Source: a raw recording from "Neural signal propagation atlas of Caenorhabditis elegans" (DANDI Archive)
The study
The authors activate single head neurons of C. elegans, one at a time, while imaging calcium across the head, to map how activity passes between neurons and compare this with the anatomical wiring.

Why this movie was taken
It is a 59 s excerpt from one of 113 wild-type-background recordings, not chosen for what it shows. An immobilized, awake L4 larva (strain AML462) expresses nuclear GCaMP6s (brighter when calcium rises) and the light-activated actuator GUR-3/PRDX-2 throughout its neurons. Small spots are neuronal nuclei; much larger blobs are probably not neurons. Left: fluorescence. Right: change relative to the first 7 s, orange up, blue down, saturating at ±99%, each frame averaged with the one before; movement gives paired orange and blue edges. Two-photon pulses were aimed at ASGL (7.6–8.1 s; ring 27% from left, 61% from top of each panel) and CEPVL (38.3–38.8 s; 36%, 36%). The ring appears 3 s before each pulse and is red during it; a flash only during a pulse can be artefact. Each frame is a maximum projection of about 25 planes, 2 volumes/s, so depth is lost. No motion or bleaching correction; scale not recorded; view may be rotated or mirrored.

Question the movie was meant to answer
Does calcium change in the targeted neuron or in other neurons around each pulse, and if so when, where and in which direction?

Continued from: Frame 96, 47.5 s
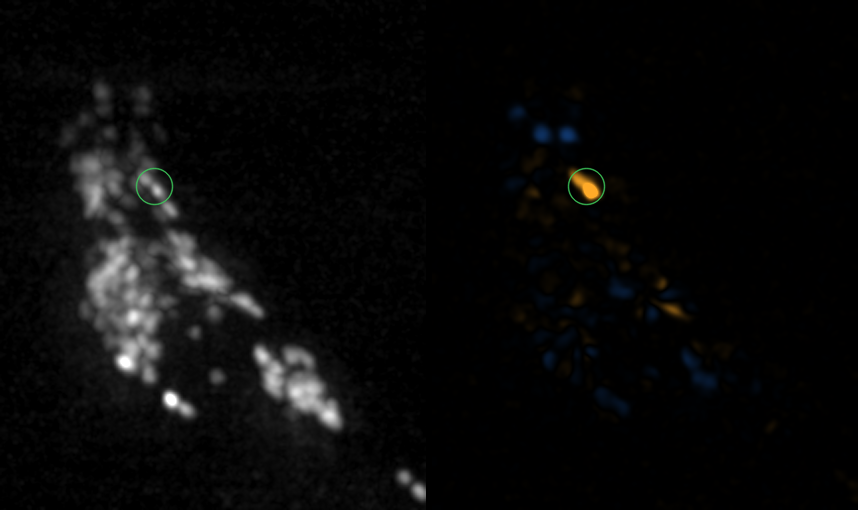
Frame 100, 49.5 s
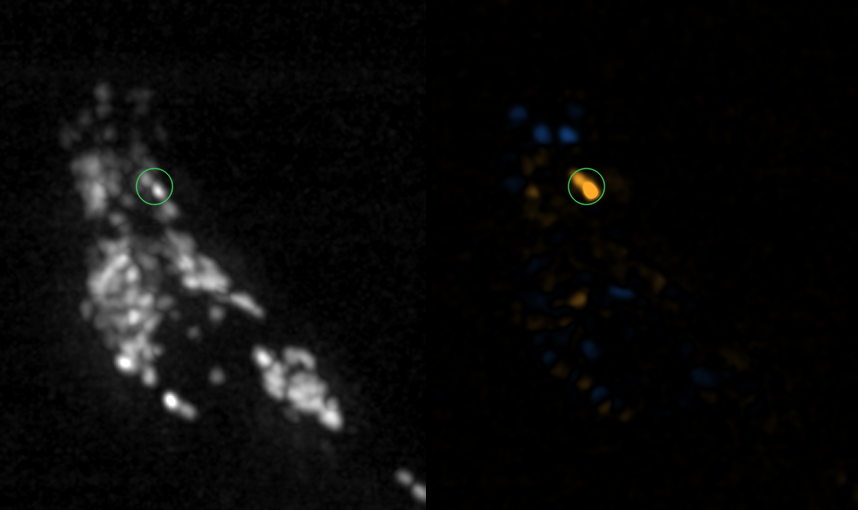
CEPVL's presumed calcium response is still sustained. The central nucleus stays several times its baseline through 49.5 s, almost 11 s after the pulse, and in the fluorescence it is bright and compact again, so its dimming at 47.5 s was probably movement rather than the start of recovery. Measured from onset, this plateau has lasted about as long as ASGL's site took to pass its peak and clearly decline. Lingering GUR-3/PRDX-2 drive, or slower calcium clearance in CEPVL, could explain the difference. The active neighbour nearer the nose remains at the higher level it reached at about 45 s.

The ventral-ganglion rise is gone by 48.0 s as the head settles, which makes recruitment by CEPVL unlikely. The neuron toward the midline, raised on average since before 20 s, is somewhat stronger from about 48.0 s. Because it was active long before this pulse and the step coincides with the shift, spontaneous activity or displacement explains it at least as well as input from CEPVL. No other neuron shows a convincing response.

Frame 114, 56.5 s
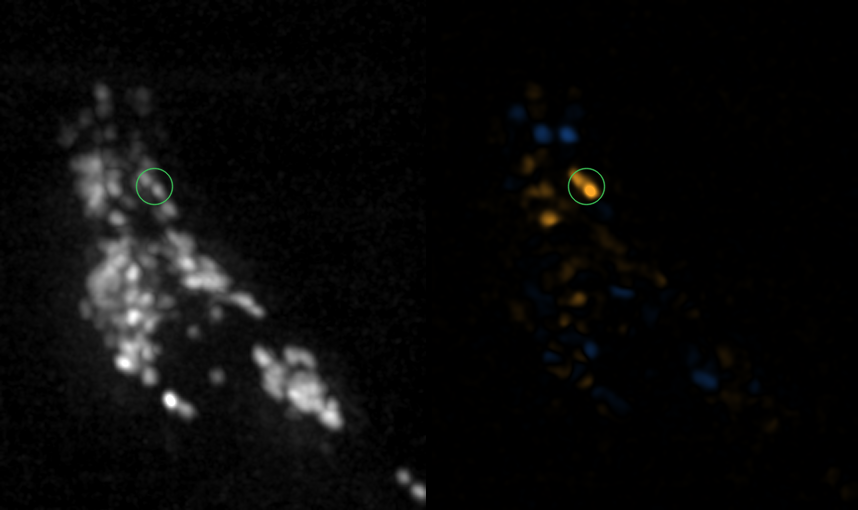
CEPVL's presumed calcium response is now recovering. The central nucleus dims in the fluorescence from about 50 s, with fluctuations, until by 56.5 s it has lost roughly a third or more of its plateau brightness and is close to its neighbour nearer the nose, which holds its level. Both remain clearly raised 18 s after the pulse. The change signal was saturated, so it hides the early part of this decline. As at ASGL's site, recovery is much slower than the rise, fitting fading GUR-3/PRDX-2 drive and gradual calcium clearance.

A neuron at the rear of the anterior ganglion, across from CEPVL, now stands out. Its nucleus strengthens in steps from about 52 s, with a burst at 54.0 s and a dip at 55.0 to 55.5 s, and has about doubled in brightness by 56.0 to 56.5 s without clear paired dark edges. Several other anterior-ganglion nuclei rise more gently at the same time while the head moves little, which looks more like slow shared activity than displacement. Some 17 s after the pulse, and without a sharp onset, recruitment by CEPVL is unproven. The neuron toward the midline stays modestly raised, and the low nuclei near the nose are unchanged.

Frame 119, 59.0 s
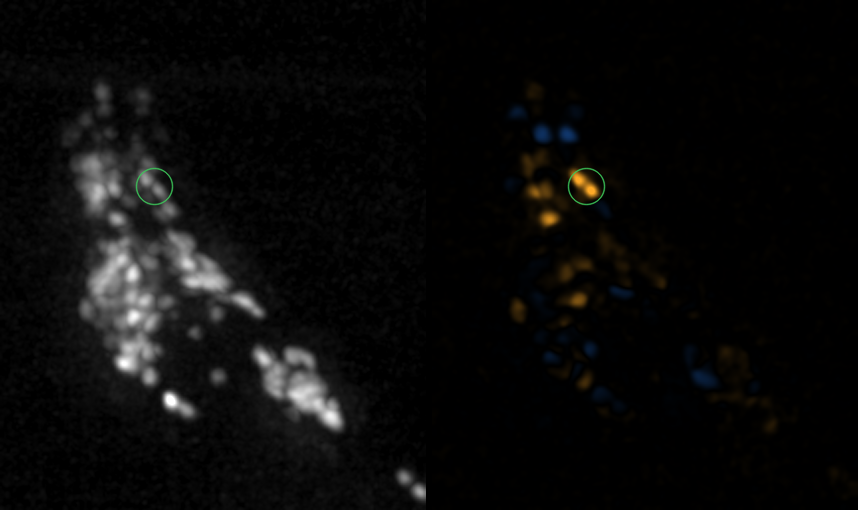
CEPVL's presumed calcium response continues to recover. The central nucleus stays clearly raised at 59.0 s, just over 20 s after its pulse, but its neighbour nearer the nose is somewhat stronger from about 57.0 s and the two nearly match. One falling while the other holds or rises suggests the neighbour is a separate cell with its own activity, already raised before the pulse, though coupling remains possible.

A slow rise is spreading through the anterior and lateral ganglia. The neuron at the rear of the anterior ganglion dips at 57.5 to 58.0 s, then ends well over twice its starting brightness. Counting CEPVL's pair, about 14 of some 80 nuclei end at least 30% above baseline, including one at the outer edge of the lateral ganglion that has been climbing over the last few seconds. The head hardly moves meanwhile, so shared network activity is more plausible than displacement, although depth changes cannot be excluded. Starting more than 10 s after the pulse, and gradually, it is hard to credit to CEPVL.

Overall, both targeted sites show delayed calcium rises with slow recovery, but spread to other neurons remains unproven; one excerpt cannot separate it from spontaneous activity and movement.

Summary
The worm's head neurons form ganglia around the nerve ring, where they exchange signals. Light acting through GUR-3/PRDX-2 should depolarize a targeted neuron, and nuclear GCaMP6s reports the calcium that follows, with a lag.

The network was nearly quiet until 7.5 s. ASGL's pulse gave a one-sweep flash at 8.0 s; two touching nuclei at its site then rose from about 9.0 s, peaked near 11.5–13 s at over twice their starting brightness and recovered slowly. The nucleus nearer the nose was close to baseline by about 30 s, while the other kept a tail until about 45 s. From about 15 s, well before any light was aimed there, a neuron at the edge of CEPVL's site climbed slowly.

CEPVL's pulse gave a broad flash at 38.5–39.0 s, mostly light artefact. A compact rise near the target's centre began at 41.0–41.5 s, was several-fold by 43.5 s, peaked near 45 s and declined from about 50 s, but was still raised at 59.0 s. Both rises grew in the dark, fitting slow actuator signalling and calcium build-up. Small head shifts, notably near 8 and 47 s, complicated signals elsewhere. In the last seconds, a slow rise spread over many anterior and lateral nuclei.

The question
The movie answers this partly. Calcium rises at both targeted sites: at ASGL's within a second of the pulse ending (9.0 s to its peak at 11.5–13 s, still raised at 18.0 s), and at CEPVL's more than two seconds after (41.0–41.5 s onward, including 47.0 s). Which nucleus is the target is not certain at either site.

Spread to other neurons is not proven. The best candidate is a dim nucleus toward the midline from ASGL that rose by about a third from 10.5 s, peaked at 12–13.5 s and was back by about 21 s; no other nucleus away from the target rose and fell in this way. A different neuron beside the ASGL pair rose from about 17 s and stayed about a third above baseline, too late to assign. CEPVL's neighbour stepped up at about 45 s, but was already active and partly overlaps it. The ventral-ganglion rise at 46.5–47.0 s lasted two sweeps and vanished as the head settled, and the rises in the anterior and lateral ganglia by 59.0 s are late and gradual. Some nuclei near the nose fall, but without a clear link to either pulse. Repeated pulses with motion correction are needed.

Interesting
1. CEPVL's presumed response starts later and stays high longer than ASGL's. The neurons may differ in actuator level, excitability or calcium clearance. In other worms of this dataset, targeted sites also rise after different delays, some only after several seconds. I am fairly sure of the timing, but not the cause; one pulse each cannot separate cell type from dose or aim. Repeating pulses at several powers, with actuator level measured, would test this.

2. Two nuclei side by side near the nose fade slowly, one from before the first pulse to about a third of its starting brightness by 30 s, the other from about 15 s to about a fifth by 45 s. The first keeps its place and, down to about 25 s, its apparent size; nuclei nearer the tip end slightly brighter; and the typical nucleus in the head does not fade. That weakens general bleaching or a shared shift. They could be a left-right pair whose calcium falls at different times. My confidence is moderate at most; identifying them and imaging beside a calcium-insensitive nuclear marker, without pulses, would test it.

3. CEPVL's neighbour is active long before the pulse, steps up at about 45 s, a few seconds after CEPVL's presumed nucleus begins to rise, and does not fall with it. It may be a spontaneously active cell, perhaps weakly coupled to CEPVL; in other work CEP neurons are linked by gap junctions to the interneuron RIH (PMC3145979), so electrical coupling is plausible for this class. Long unstimulated recordings, stimulation of each cell alone, and gap-junction mutants would help.

